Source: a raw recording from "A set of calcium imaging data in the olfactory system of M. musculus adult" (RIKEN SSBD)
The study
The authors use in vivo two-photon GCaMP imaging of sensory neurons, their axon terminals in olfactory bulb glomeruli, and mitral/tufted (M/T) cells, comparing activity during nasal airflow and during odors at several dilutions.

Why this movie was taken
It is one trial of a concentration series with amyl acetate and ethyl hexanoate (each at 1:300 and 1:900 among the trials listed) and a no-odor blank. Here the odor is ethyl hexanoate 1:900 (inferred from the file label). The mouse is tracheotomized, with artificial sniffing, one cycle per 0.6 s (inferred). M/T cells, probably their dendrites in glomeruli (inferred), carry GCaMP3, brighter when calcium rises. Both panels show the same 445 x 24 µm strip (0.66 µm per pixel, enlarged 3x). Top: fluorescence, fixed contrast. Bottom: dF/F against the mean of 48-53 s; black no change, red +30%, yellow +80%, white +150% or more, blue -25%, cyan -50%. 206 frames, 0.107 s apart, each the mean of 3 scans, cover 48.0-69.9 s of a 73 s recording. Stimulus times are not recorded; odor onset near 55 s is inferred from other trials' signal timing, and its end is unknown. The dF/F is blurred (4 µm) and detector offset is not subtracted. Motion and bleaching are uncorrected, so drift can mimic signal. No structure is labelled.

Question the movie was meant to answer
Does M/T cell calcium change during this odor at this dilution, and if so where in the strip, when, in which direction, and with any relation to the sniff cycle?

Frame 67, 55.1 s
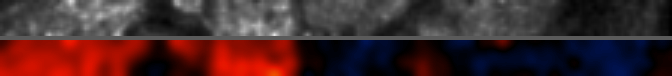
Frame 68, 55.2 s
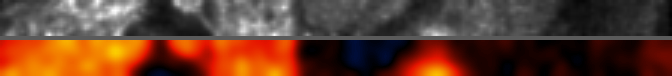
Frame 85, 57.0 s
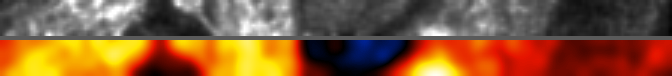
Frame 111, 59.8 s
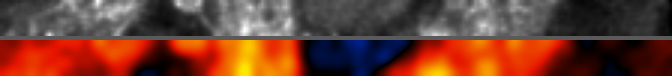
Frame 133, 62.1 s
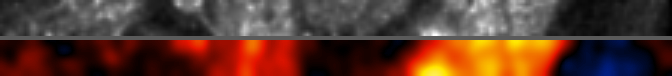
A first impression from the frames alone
Two glomeruli excited together and almost equally show opposite aftereffects on airflow drive. Seen: both patches start rising at 55.1 s and reach about 80-85%. After odor the end patch is suppressed and nearly pulse-free, while the first central patch pulses at about twice its pre-odor size and stays above its old mean. Response size therefore does not predict the sign of the aftereffect. One difference during odor is that the end patch pulses with each sniff while the first central patch stays raised with little ripple. Inference: the aftereffect may depend on receptor identity, on odor affinity and slow unbinding (residual odor exciting one, adaptation silencing the other), or on local circuit state.

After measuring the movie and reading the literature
Similar odor responses, opposite aftereffects in two glomeruli
In one mouse, in both trials with ethyl hexanoate, two smell-processing patches responded about equally strongly, but afterwards one no longer responded to sniffs of plain air while the other responded one and a half to two times as strongly; the silencing did not follow a different odor that did not excite that patch.

What could not be tested comes first: there is no axon-terminal movie of this strip, no airflow or odor trace, no second mouse and no recording to recovery. The cause of what follows is inferred.

Before odor each patch pulses with the artificial sniff at 1.67 Hz, the end patch about 130° apart from the first central patch, C1. Ethyl hexanoate 1:900 excites both from 55.05 s to nearly the same peak (86% and 85%). Afterwards they part. The end patch sinks below its old troughs, and its pulse, measured along its own earlier phase, is gone (-0.10). C1 stays raised with pulses 1.93 times as large. The opposite pair appears in 2 of 2 ethyl hexanoate trials. In 2 of 2 amyl acetate trials the end patch is neither excited nor silenced, and C1 is again enlarged; the blank shows neither effect. Movement, saturation, and patch subdivision do not explain it. The observation is confirmed.

Several measurements narrow it. Divided by its raised level, C1's gain under ethyl hexanoate is 1.48 and 1.34, and at 1:300 it appears only after about 66 s. Only 2 of 12 excited patch-trials end in silencing, both in the end patch. The bright spot at the strip's edge, the most excited patch under ethyl hexanoate, is enlarged instead (3.00 and 2.55). A never-excited patch rises in level but not clearly in relative pulse size, so a general facilitation is not established. The blank is not inert: one patch rises 42%.

The reader's claim that response size does not predict the sign holds for this pair. As a rule it is unsupported: across the strip, aftereffect rises with response after amyl acetate (0.42 and 0.77) and not after ethyl hexanoate (-0.00 and 0.08).

Adapted sensory input is the likeliest cause of the silencing (about 50%), since M/T suppression elsewhere nearly always mirrored reduced glutamate input (PMC8059884). It needs a receptor- or circuit-specific factor, because other excited patches were spared. Inhibition in the bulb remains possible. For C1, residual odor fits the later timing at the higher dose, but C1 dips and climbs again at 1:300; rebound is open.

The nearest opened paper, PMC4585128, reports reduced odor responses after long odor exposure, attributed to the periphery. What is left as new is loss of plain-air drive beside an equally excited neighbor that gains. The probable source (Iwata et al. 2017) and the odor-afterimage paper could not be read, so novelty is provisional. The decisive test is terminal imaging of these glomeruli through recovery.

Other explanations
1. Residual odor exciting C1 (about 40% as a contributor). For: end crosses baseline at 62.4 s (1:900) and 63.5 s (1:300), C1's dip is at 63.3 and 65.1 s, later at the higher dose. Against: at 1:300 C1 falls to -4%, then climbs to +29%; simple decay would not. Fading inhibition of C1 could rescue it.
2. Inhibition within the bulb, or slow M/T hyperpolarization, silencing end (about 30%). For: C2 loses its pulses during odor, so airflow drive can be inhibited here. Against: it must last over 7 s in one glomerulus while neighbors are raised.
3. Inverse action of residual ethyl hexanoate on end's receptor (about 10%): the same odor first excites it.
4. Airflow or valve change. The blank is not inert: far patch +42%, spot +13%, end -11% at 55.3-61 s, so the blank line or valve carries some stimulus. It leaves no lasting aftereffect. Cannot explain end (<5%); about 10% for enlargement.
5. Motion, focus, bleaching, saturation, display scaling (<3%).
6. Trial order: ethyl hexanoate files are numbered last (19, 20). End pulses normally at the start of trial 20 (0.19), so it had recovered if numbers follow acquisition; order and odor are otherwise not separable.

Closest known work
Nearest opened: PMC4585128: 30 s of odor reduces later glomerular odor responses for minutes, attributed to reduced peripheral input. Same: use-dependent loss after odor. Left as new: loss of plain-air sniff drive, with an equally excited neighbor enlarged in the same trial.
- PMC8059884 (opened): respiratory coupling, adapting, facilitating and suppressive patterns differ among glomeruli for one odor; M/T suppression mirrors glutamate input. Same: diversity, pulsed versus tonic. Differs: post-odor airflow drive not tested in the passages read.
- PMC3761593 (Patterson 2013, 'Odor representations ... persist as an odor afterimage'): tried, not open; only the title is verified, and it may be nearer than either.
- PMC7378796 (opened): sniff-locking and mechanosensation background; no post-odor test in the passages read.
- PMC3610170 (opened): offset responses there can follow sniff bursts; a fixed artificial sniff should exclude that.
- PMC8369031 (opened): adaptation review.
- PMC8127944 and PMC4672005, opened: nothing on post-odor airflow drive in the passages read.
- PMC4299258, PMC2227320: tried, not open.

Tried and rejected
- Motion, focus, saturation, display scaling: rejected.
- Processing: frames are means of 3 scans, about 5.6 per sniff, which blunts pulses equally before and after; the blur and shared baseline affect the dF/F panel, yet the unblurred-to-4-µm gray panel, thirds of each patch and the phase projection agree. The excerpt ends at 69.9 s, so recovery is unseen.
- Neighbor signal as the end's remaining ripple: supported by phase projection (-0.10, -0.07).
- Silencing after any odor: rejected by amyl acetate.
- General facilitation of all patches: weakened by C2 and C3.
- Monotonic decay of residual odor as the whole account of C1: disfavored.
- Tile p values not used: tiles within a glomerulus are not independent.
- The blank's gray panel is brighter and one patch responds in it, so it is an imperfect control.

